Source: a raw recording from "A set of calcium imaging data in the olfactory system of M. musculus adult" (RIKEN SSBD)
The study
In vivo two-photon GCaMP imaging of sensory neurons, their axon terminals and mitral/tufted cells in adult mice, comparing activity during nasal airflow and during odors at several dilutions.

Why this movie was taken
It is one trial of a concentration series (blank; 1:8100, 1:2700, 1:900, 1:300). A living, tracheotomized mouse received a mixture containing valeraldehyde at 1:300 (inferred from the file label; proportions unknown; the file name suggests a second component, "Bz"). GCaMP3, brighter when calcium rises, reports mitral/tufted cells, inferred to be dendrites in glomeruli. Artificial sniffing, one cycle per 0.6 s (inferred). Both panels show the same 509 x 24 µm strip. Top: fluorescence, lightly smoothed. Bottom: dF/F against the mean of 48-53 s, 4 µm blur: black no change, red +30%, yellow +80%, white +150% or more, blue -25%, cyan -50%. 207 frames, 0.106 s apart, each the mean of 3 scans, cover 48.0-69.8 s of a 73 s recording. Stimulus times were not recorded; onset near 55 s is inferred from sampled trials of the series. There is no motion or bleaching correction, so tissue shifts or focus changes can look like dF/F changes.

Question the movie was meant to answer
Does fluorescence along the strip change around the inferred odor time, and if so where, in which direction, and with what timing relative to the sniff cycle?

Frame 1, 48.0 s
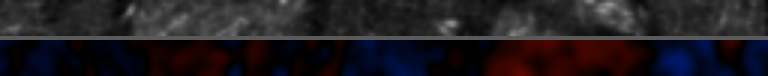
Mitral and tufted cells, the output neurons of the olfactory bulb, are resting between odors here, but they are probably not silent. Each usually sends its main dendrite into one glomerulus, where axons of sensory neurons sharing one odorant receptor release glutamate onto it. Periglomerular and other local interneurons inhibit both partners, and the mitral/tufted cells carry the result to the cortex. The brighter, mottled patches of GCaMP3 are probably dendritic tufts in separate glomeruli, and the dim gaps are probably the tissue between them.

In other work, nasal airflow alone drives some sensory neurons mechanically, so glomeruli can cycle with sniffing before any odor arrives. The tracheotomy separates breathing from nasal flow, so the experimenter sets the sniff. A strong valeraldehyde mixture will test how odor input and inhibition reshape that rhythm.

At this moment one bright tuft region and its surroundings sit modestly above their own baseline mean, a second mottled patch rises more weakly, and neighboring stretches lie slightly below. That unevenness could reflect glomeruli at different points of the sniff cycle, spontaneous activity, noise or slight tissue movement. A single frame cannot separate these; a repeat about every 0.6 s would favor airflow.

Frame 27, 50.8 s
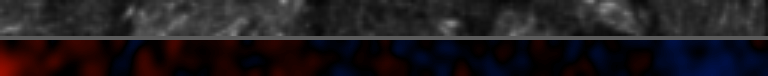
Before the inferred odor time, the mitral/tufted dendrites already cycle with the artificial sniff, without a lasting rise or fall. GCaMP3 in the bright tufts, including the two patches beside the dark gap and the gap itself, crests at 48.5, 49.1, 49.7 and 50.3 s and dips in between, swinging about 10% either way every 0.6 s. The broad mottled patch crests with the tufts at about half that size. The stretch beyond the tufts and, more weakly, the far end beyond the patch move nearly oppositely, dipping by a few percent when the tufts crest.

Opposite swings rule out a uniform change in brightness, and the tissue shows no sideways movement in step with the cycle, although small focus movement is harder to exclude. Airflow drive is therefore the likeliest cause: in other work, airflow alone excites about half of glomeruli in the bulb [PMC13116878], and a blank trial of this strip shows the same interval in the patch and the stretch beyond. Receptor neurons with different mechanical sensitivity, or local inhibition in some glomeruli, could set the different phases.

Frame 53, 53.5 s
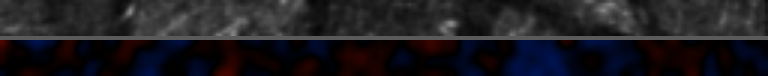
The mitral/tufted dendrites keep following the sniff cycle around resting calcium. GCaMP3 in the bright tufts dips at 51.2, 51.8, 52.4 and 53.0 s and crests at 51.5, 52.1, 52.7 and 53.3 s, unbroken since the start, so airflow drive to this region now looks firm. The broad mottled patch follows in the same phase with smaller swings.

The stretch beyond the tufts keeps its nearly opposite phase: it crests at 51.9, 52.5 and 53.0 s, when the tufts are low. Its crests there reach about +15% because a slower rise lasting roughly a second is added to the rhythm; this settles by about 53.3 s. The far end shares a weaker version, to about +9%. Because the phases hold through it, this is probably spontaneous or modulatory activity added to the sniff drive, rather than a change of rhythm.

A bright process at the far-end border of the mottled patch rises to about +12% while the adjoining patch dips near 51.8 s. It may be a dendrite at another sniff phase, or slight tissue movement may carry it in and out of focus.

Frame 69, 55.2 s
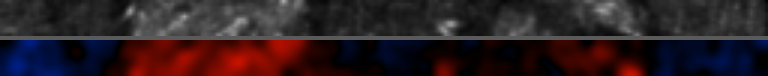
The mitral/tufted dendrites in the broad mottled patch have probably begun responding to the odor. GCaMP3 there is low at 54.1 and 54.7 s, near its mean at 54.9 s and about +6% at 55.0-55.1 s, an ordinary airflow crest. At 55.2 s, when that crest should be fading, it instead climbs to about +15% across the whole patch, beyond any earlier swing. The rise stops near the patch borders without paired gains and losses at its edges, so a sideways shift explains it poorly; a focus change remains possible. Probably, receptor neurons bind odorant and release glutamate, and the depolarized dendrites admit calcium. One frame near the inferred onset cannot show whether this lasts.

The bright tufts continue their airflow cycle, cresting at 53.8, 54.5 and 55.1 s and dipping at 54.3 and 54.8 s. They are only slightly raised at 55.2 s, already falling from the last crest, so the patch has now parted from the rhythm they shared.

Both ends of the strip are slightly low, as they usually are just after a tuft crest, so no new inhibition is needed to explain them.

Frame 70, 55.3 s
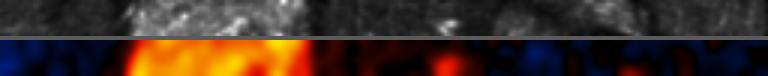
The odor response is now under way: mitral/tufted dendrites throughout the broad mottled patch take up calcium together, and GCaMP3 climbs from roughly +20% to about +50-80% in a tenth of a second. The texture of the patch stays in place as it brightens and the gain stops sharply at both borders, while the bright tufts farther along sink back toward their mean. That makes a focus change or sideways shift much less likely than it seemed at 55.2 s.

The patch is about 120 µm wide, so it is probably one large glomerulus or two adjoining ones whose receptors bind the mixture. In other work, sister mitral/tufted cells share receptor-neuron input and are coupled by gap junctions and glutamate spillover, which could explain the near-simultaneous rise.

A small bright spot in the dim stretch also rises to about +30%, perhaps a separate dendrite. The far end beyond the patch stays slightly low, with no clear deepening of inhibition.

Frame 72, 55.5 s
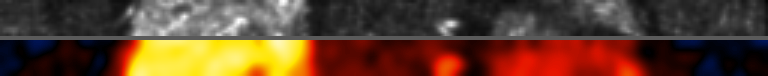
The odor response is spreading from one glomerular region to a second. Mitral/tufted dendrites in the broad mottled patch climb to about +90% by 55.4 s, then barely rise further, so calcium entry and removal are probably near balance there at the crest of the first odor sniff, with GCaMP3's kinetics smoothing the signal.

The dendrites around the bright tufts lag by about two tenths of a second: near their mean at 55.3 s and only faintly up at 55.4 s, they jump to roughly +25% at 55.5 s, including the tissue between the two patches. Their next airflow crest is due about now, near 55.7 s, but those crests reached only about +10%. So odor drive is probably added to the airflow pulse. Their receptors may bind the mixture more weakly, since in other work weaker drive lengthens latency, or local inhibition may delay them.

The dim stretch rises slightly, perhaps through sparse dendrites or out-of-focus fluorescence, and its bright spot strengthens. Both ends stay near baseline, arguing against a whole-field focus change and showing no clear inhibition.

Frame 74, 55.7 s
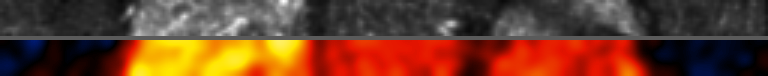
The odor response has recruited a third region: dendrites in the dim stretch between the mottled patch and the bright spot climb from about +10% to +30% in two tenths of a second. This rise comes while GCaMP3 in the mottled patch eases from its peak to about +70-75%, so out-of-focus light from that patch, suggested at 55.5 s, is now an unlikely main cause. The stretch is about 100 µm wide and ends at a less responsive gap, so it is probably a glomerulus with low resting fluorescence, not merely tissue between glomeruli. Odor may not be its only drive: in a blank trial of the same strip this stretch also rises by about 10% at this time, so a change in airflow or a trace of odor may contribute.

The bright tufts crest at about +35% at 55.6 s and then start to ease, and the small bright spot slips back, having peaked before its surroundings. Three regions therefore start in sequence within about one sniff, probably reflecting different receptor drive and local inhibition. The mottled patch's easing could mark the sniff's falling phase, inhibition or adaptation; a renewed rise next cycle would favor the sniff. Both ends stay near baseline.

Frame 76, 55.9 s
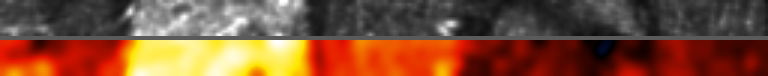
The second wave of the odor response has arrived, and the glomerular regions now diverge. Mitral/tufted dendrites in the mottled patch climb again, from about +70-75% to roughly +110%, about 0.6 s after their first rise. This is the renewed rise that would favor the sniff: a fresh pulse of odorant probably adds calcium before the first load is cleared. One repeat is not yet a rhythm.

The dim stretch builds to about +40%, and its bright spot recovers with it. Dendrites at the far end beyond the mottled patch, until now near baseline, jump to almost +30% within a tenth of a second, probably a weaker or delayed input crossing threshold.

The bright tufts instead lose most of their gain in two tenths of a second, returning to about +10%. That speed alone does not prove inhibition: before the odor, GCaMP3 here fell nearly as fast in the second half of every sniff, and this is where the airflow pulse should be falling too. The pulse of drive has probably ended while calcium is pumped out, with inhibition perhaps adding to the drop. Whether the tufts rise again with the next sniff will separate the two. The stretch beyond them rises only faintly.

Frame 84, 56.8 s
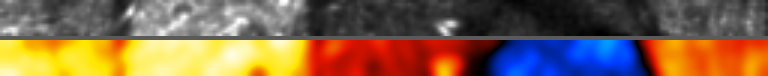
The odor now excites some glomerular regions while suppressing another. Mitral/tufted dendrites of the bright tufts are back at their mean by 56.1 s, slip below it from 56.2 s and sink to about -20 to -30% by 56.8 s. Their airflow crests, due near 56.3 and 56.8 s, do not appear, so the sniff rhythm that drove them before the odor is lost together with the calcium it maintained. Both patches and the dark gap fall together across about 90 µm, suggesting one glomerulus, while both neighboring stretches stay raised, which disfavors a focus change. Periglomerular or short-axon cells may silence these dendrites; alternatively the odor may silence their receptor neurons, as antagonists in mixtures can in other work [PMC7335155].

The mottled patch peaks at 56.1 and 56.7 s, strengthening the case for sniff locking. Its odor pulses come about 0.2 s earlier in the cycle than its airflow pulses did, so odorant and airflow drive it at different moments. The dim stretch peaks near 55.9 and 56.4 s, about 0.2 s ahead of the patch, whereas its bright spot follows the patch and may belong to different cells. Input builds over successive sniffs at the far end, to about +90%, and beyond the tufts, to about +50%.

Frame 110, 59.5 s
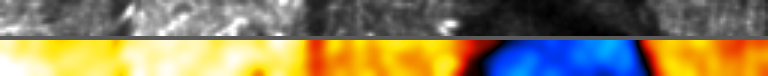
About four seconds into the response, the mitral/tufted dendrites hold a steady pattern of excitation and suppression, and sniff timing modulates the excited regions. Folded onto the inferred 0.6 s cycle, the dim stretch is low at 56.8 and 58.6 s (about +25-35%) and high at 57.7 and 59.5 s (about +55-70%), matching its earlier peak phase. The mottled patch and the stretch beyond the tufts are both lowest at 58.2 s and highest near 59.1 s, when the dim stretch is only modestly raised. Fixed phase differences therefore now look likely, probably set by receptor drive and local inhibition.

The far end shares the patch's phase and climbs past +100% in places. Together with the upward drift in the dim stretch and beyond the tufts, this shows no overall adaptation yet. The bright spot stays high when its surroundings fall, supporting a separate dendrite.

The bright tufts stay at about -25 to -40% with no clear cycling. Probably sustained inhibition holds their calcium near its floor across each sniff.

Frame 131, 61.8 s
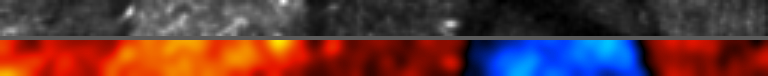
The excitation is now collapsing while the suppression persists, so the odor has probably ended or is being withdrawn. Until 61.0 s the pattern holds. Every excited region still pulses once per sniff: dendrites in the mottled patch swing between about +100% and +135%, cresting at 59.7, 60.3 and 60.9 s, and the dim stretch crests about 0.2 s before each of these, so both are firmly sniff-locked with a fixed phase difference.

The next pulse, near 61.4 s, is weak everywhere, and relatively weakest at the far end and beyond the tufts, where it reaches little more than half the previous crest. By 61.8 s the patch falls to about +45-50%, the far end to +30%, and the dim stretch to +15%, below its earlier troughs. Receptor drive is probably fading as GCaMP3 unloads calcium.

The bright tufts stay near -25 to -40%, arguing against a general brightness loss. Their low signal now reaches the dim stretch's border, probably because fading excitation unmasks suppression there. Inhibition outlasting drive, or slow recovery of ongoing firing, could explain the persistence.

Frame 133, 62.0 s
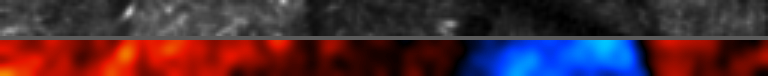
The mitral/tufted dendrites of the mottled patch are losing their odor-driven calcium quickly, and excitation is no longer strongest there. GCaMP3 across the patch falls from about +45-50% to +20-25% in two tenths of a second, roughly halving, with a time constant near 0.3 s. The sensor can follow a fall of this speed (about 0.15 s decay from high calcium in other work [PMC4429559]), so the curve probably reflects pumps and exchangers clearing the load after calcium entry has nearly stopped. The next odor pulse was due about now, one sniff after the weak one near 61.4 s, but none interrupts the decline. A sniff trough alone therefore explains it poorly; the drive has probably been withdrawn.

The dim stretch sinks to about +5%, and its bright spot now fades with it, though the two separated earlier. The far end and the stretch beyond the tufts, which weakened most at 61.4 s, ease more slowly, to about +25% and +10-15%, so decline is not uniform; some residual input or slower clearance may hold them up.

The bright tufts remain at about -25 to -45%, with no sign yet that ongoing firing is returning.

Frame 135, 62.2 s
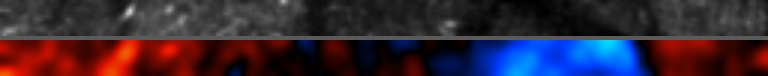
The mitral/tufted dendrites keep unloading odor-driven calcium in step across the mottled patch. In two tenths of a second, GCaMP3 falls by about 15 points in both halves: from roughly +25-30% to +10-20% in the half toward the far end, and from about +20% to +5% in the half next to the dim stretch. The first half stays a little higher but does not hold its level, so the patch gives no good sign of being two separate glomeruli. Only a bright process at the far-end border stays up, at about +40%; it may be a dendrite of other cells, or slight tissue movement may have brought it into focus.

The dim stretch is back around baseline; its small dips are within the pre-odor fluctuation. At the bright spot, however, dendrites slip to about -5 to -10%, extending the low signal outward from the suppressed tufts, as expected if fading excitation unmasks inhibition there.

The far end eases slightly, the stretch beyond the tufts falls to about +10%, and the tufts stay suppressed. The decline has run smoothly past the time of the next odor pulse, so the odor drive has probably ended.

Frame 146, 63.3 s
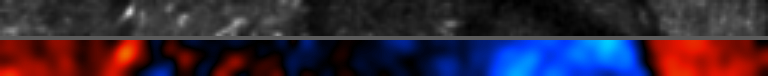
The mitral/tufted dendrites are settling after the odor drive, but the stretch beyond the bright tufts recovers calcium rather than continuing to decline. GCaMP3 there dips to about +5% at 62.4 s, then builds to +20-30% by 63.3 s. This climb outlasts one sniff, so it probably reflects more than cycling, perhaps rebound or release from inhibition. The adjoining tufts stay near -25 to -45%, and the gain fills the stretch, so a sideways shift explains it poorly.

The mottled patch and far end pulse again at 62.6 and 63.2 s, one sniff apart, to only about +10-20%, so a sniff trough cannot explain the collapse. In the patch these pulses keep the phase of the odor pulses, about 0.2 s earlier in the cycle than its airflow pulses before the odor. A trace of odor lingering in the nose, or lasting changes in inhibition, may therefore drive them rather than airflow alone.

The bright spot sinks to about -10 to -15%, clearly below rest, while the dim stretch around it stays at or just under baseline. Suppression therefore follows excitation there too, again suggesting different cells. The bright border process stays high, at about +30-40%.

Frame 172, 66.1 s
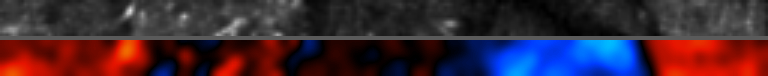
The network has settled into a lasting after-state: the tufts stay suppressed, the dendrites beyond them stay raised, and the rest moves around baseline. GCaMP3 in the bright tufts remains around -25 to -45% more than four seconds after the excitation collapsed, and no sniff rhythm returns there. The stretch beyond holds about +20-35%, too long for leftover odor calcium. Prolonged inhibition beside a rebound or continued input is likely: in weaker-odor trials of the same strip, the tufts also fall and then recover over seconds with their rhythm. The outlines of the dendrites keep their places within about a micrometer, though a small focus change cannot be excluded.

The mottled patch and far end pulse together every 0.6 s throughout, by about 5%, the patch still near its odor phase rather than its pre-odor one. That fits residual odor drive, or inhibition that has shifted the airflow pulse. The patch otherwise rests slightly below baseline until about 65 s.

The bright spot lifts from about -15% at 63.6 s to a weak sniff-timed swing around -5%, probably as its inhibition lifts, while the dim stretch returns from just below baseline. The border process holds +30-50%, for which slight refocusing remains possible.

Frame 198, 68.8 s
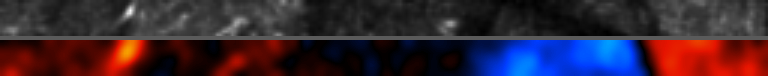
The after-state persists: the tufts remain suppressed at about -25 to -45% and the dendrites beyond them stay raised at about +20-35%. Relaxation is only beginning: averaged over the tufts, GCaMP3 has regained about three points since 63 s, against the direction expected of bleaching. Their sniff rhythm is still missing. A very slow release from inhibition fits this, and so would receptor neurons still silenced or desensitized by a strong odor; a steady local focus change is less natural but not excluded.

Sniff-timed drive grows elsewhere. Dendrites at the far end crest at 66.2, 66.8, 67.4, 68.1 and 68.6 s, and the mottled patch follows every cycle about 0.05 s later, with crests near +10-20% that have strengthened since 64 s. Its phase still lies close to that of its odor pulses. The bright spot has recovered to swing around baseline with the patch, and the dim stretch is at baseline, so recovery there looks essentially complete.

The border process runs oppositely to the far end, reaching almost +60% when it is low. It may be a separate dendrite at another sniff phase, but sniff-linked movement into focus would look similar.

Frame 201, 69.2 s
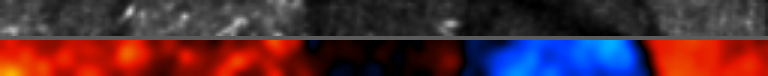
Weak, sniff-timed drive probably still reaches the recovered mitral/tufted dendrites, and one fresh pulse shows here from trough to rise. GCaMP3 at the far end stays low, near +5-20%, through 69.0 s, climbs to about +20-40% by 69.1 s and reaches +30-60% at 69.2 s. Dendrites in the mottled patch follow about a tenth of a second later, rising from around baseline to roughly +15-40%. The far-end high comes about two sniff intervals after the 67.9 s one, as airflow drive predicts. The lead could reflect stronger or earlier receptor input there.

The gain spans both regions without matching losses, so a sideways shift explains it poorly. The border process, however, eases from about +60% to +45% as its neighbors rise, again opposite in phase; sniff-linked focus movement therefore remains possible.

The dim stretch stays near baseline, although its bright spot rises slightly. The tufts remain suppressed and the dendrites beyond them raised, so the lasting after-state does not visibly relax.

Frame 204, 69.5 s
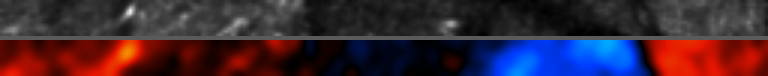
The fresh pulse of weak drive passes, and the mitral/tufted dendrites return toward their trough, completing roughly one sniff-length cycle. GCaMP3 at the far end falls first, from about +30% at 69.2 s to +15-20%. Dendrites in the mottled patch peak a tenth of a second later, near +25% at 69.3 s, then drop to about +10% by 69.5 s. The lag therefore holds at the peak as well as on the rise, which supports a slightly earlier or stronger input at the far end.

The bright spot rises to about +15-25% at 69.3 s and fades with the patch, while the dim stretch around it only slips slightly below baseline. This again suggests that it belongs to different cells.

The border process brightens from about +40% to almost +50% as its neighbors fall. This repeats the opposite swing of earlier cycles and fits either another sniff phase or sniff-linked focus movement. The fall in the patch needs no such help: it matches the decline after each of its earlier pulses, as calcium is cleared between sniffs. The suppressed tufts and raised dendrites beyond them barely change.

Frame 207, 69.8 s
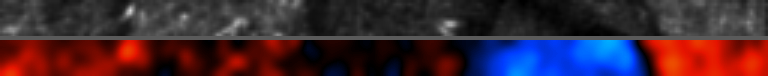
The mitral/tufted dendrites receive another pulse of weak, probably sniff-timed drive, one cycle after the last. GCaMP3 in the mottled patch is at its trough, near +2-5%, at 69.6-69.7 s, with small areas below baseline beside the border process, then begins to climb, to about +10% by 69.8 s. The far end hardly changes, near +15-17%, so this cycle does not repeat its lead over the patch. The bright spot revives with the patch, to about +10-15%, while the dim stretch only returns to baseline.

The stretch beyond the tufts also dips at 69.6 s and rebounds by 69.8 s, so some sniff modulation probably rides on its lasting elevation, as it did during odor. The border process again runs oppositely, easing from about +48% to +35%, which leaves sniff-linked focus movement possible.

The tufts stay near -25 to -45% without cycling. Recording ends before this after-state relaxes. Prolonged inhibition or silenced receptor input fits it best, since the rhythm as well as the level is lost, but a lasting local focus change is not excluded.

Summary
Mitral/tufted dendrites receive glutamate from receptor neurons, while local interneurons inhibit both partners, so GCaMP3 reports the balance. From 48 to 55 s, calcium cycled with the 0.6 s sniff: the bright tufts swung about 10% either way, the mottled patch followed more weakly, and the far end, dim stretch and stretch beyond the tufts moved nearly oppositely. At 55.2 s, the patch began responding to the odor, reaching about +90% by 55.4 s and +120-130% with the second wave at 56.1 s. The tufts crested at about +35% at 55.6 s, then fell below baseline from 56.2 s and lost their rhythm. The dim stretch joined by 55.7 s, and the far end and the stretch beyond the tufts between 55.8 and 56.1 s. Sniff-locked excitation and flat suppression held until about 61 s; after one weak pulse near 61.4 s, excitation collapsed with a time constant near 0.3 s, probably as odor ended. The tufts stayed at about -25 to -45%, regaining only about three points by 69.8 s, and the dendrites beyond them stayed at about +20-35%. The far end and patch kept weak sniff-timed pulses, the patch still near its odor phase.

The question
Answered for place, direction and sniff timing; less so for cause. Fluorescence rises in sequence in the patch, tufts, dim stretch, far end and stretch beyond, and then falls in the tufts alone. Every excited region repeats at 0.60 s: the dim stretch leads the patch by about 0.2 s in each odor cycle, the far end and the stretch beyond share the patch's phase, and the patch pulses about 0.2 s earlier in the cycle than it did before odor. The tissue shows no sideways movement in step with the sniff. In the three weaker-odor trials, the patch also rises between 55.1 and 55.9 s and the tufts also dip; in the blank neither happens, but the dim stretch rises by about 10%, so airflow or trace odor may contribute there. The blank's tufts also cycled little, so it is an imperfect control. No airflow trace fixes inhalation, and focus movement was not measured.

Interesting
1. The bright tufts stay above rest for about 0.6 s, one sniff, before suppression, and the crest is about three times their airflow pulses. Odor and airflow input may be overtaken by interneuron inhibition, or the odor may silence their receptor neurons. I am confident in the sequence, less in its cause. Imaging receptor terminals and locally blocking GABA receptors would test it.

2. The tufts stay dark and without rhythm for at least eight seconds after excitation collapses. In the weaker-odor trials their rhythm persists or returns and the level recovers over seconds, which favors prolonged inhibition or silenced input over a focus shift. My confidence in the biology is moderate. A longer recording with a calcium-independent red marker, plus electrical recording, would test it.

3. After the odor, the mottled patch keeps pulsing near its odor phase instead of its earlier airflow phase. Odor lingering in the nose or altered inhibition could do this. I am confident in the phase shift, less in its cause. Recording airflow and odor concentration, varying sniff rate and following the rhythm for longer would test it.

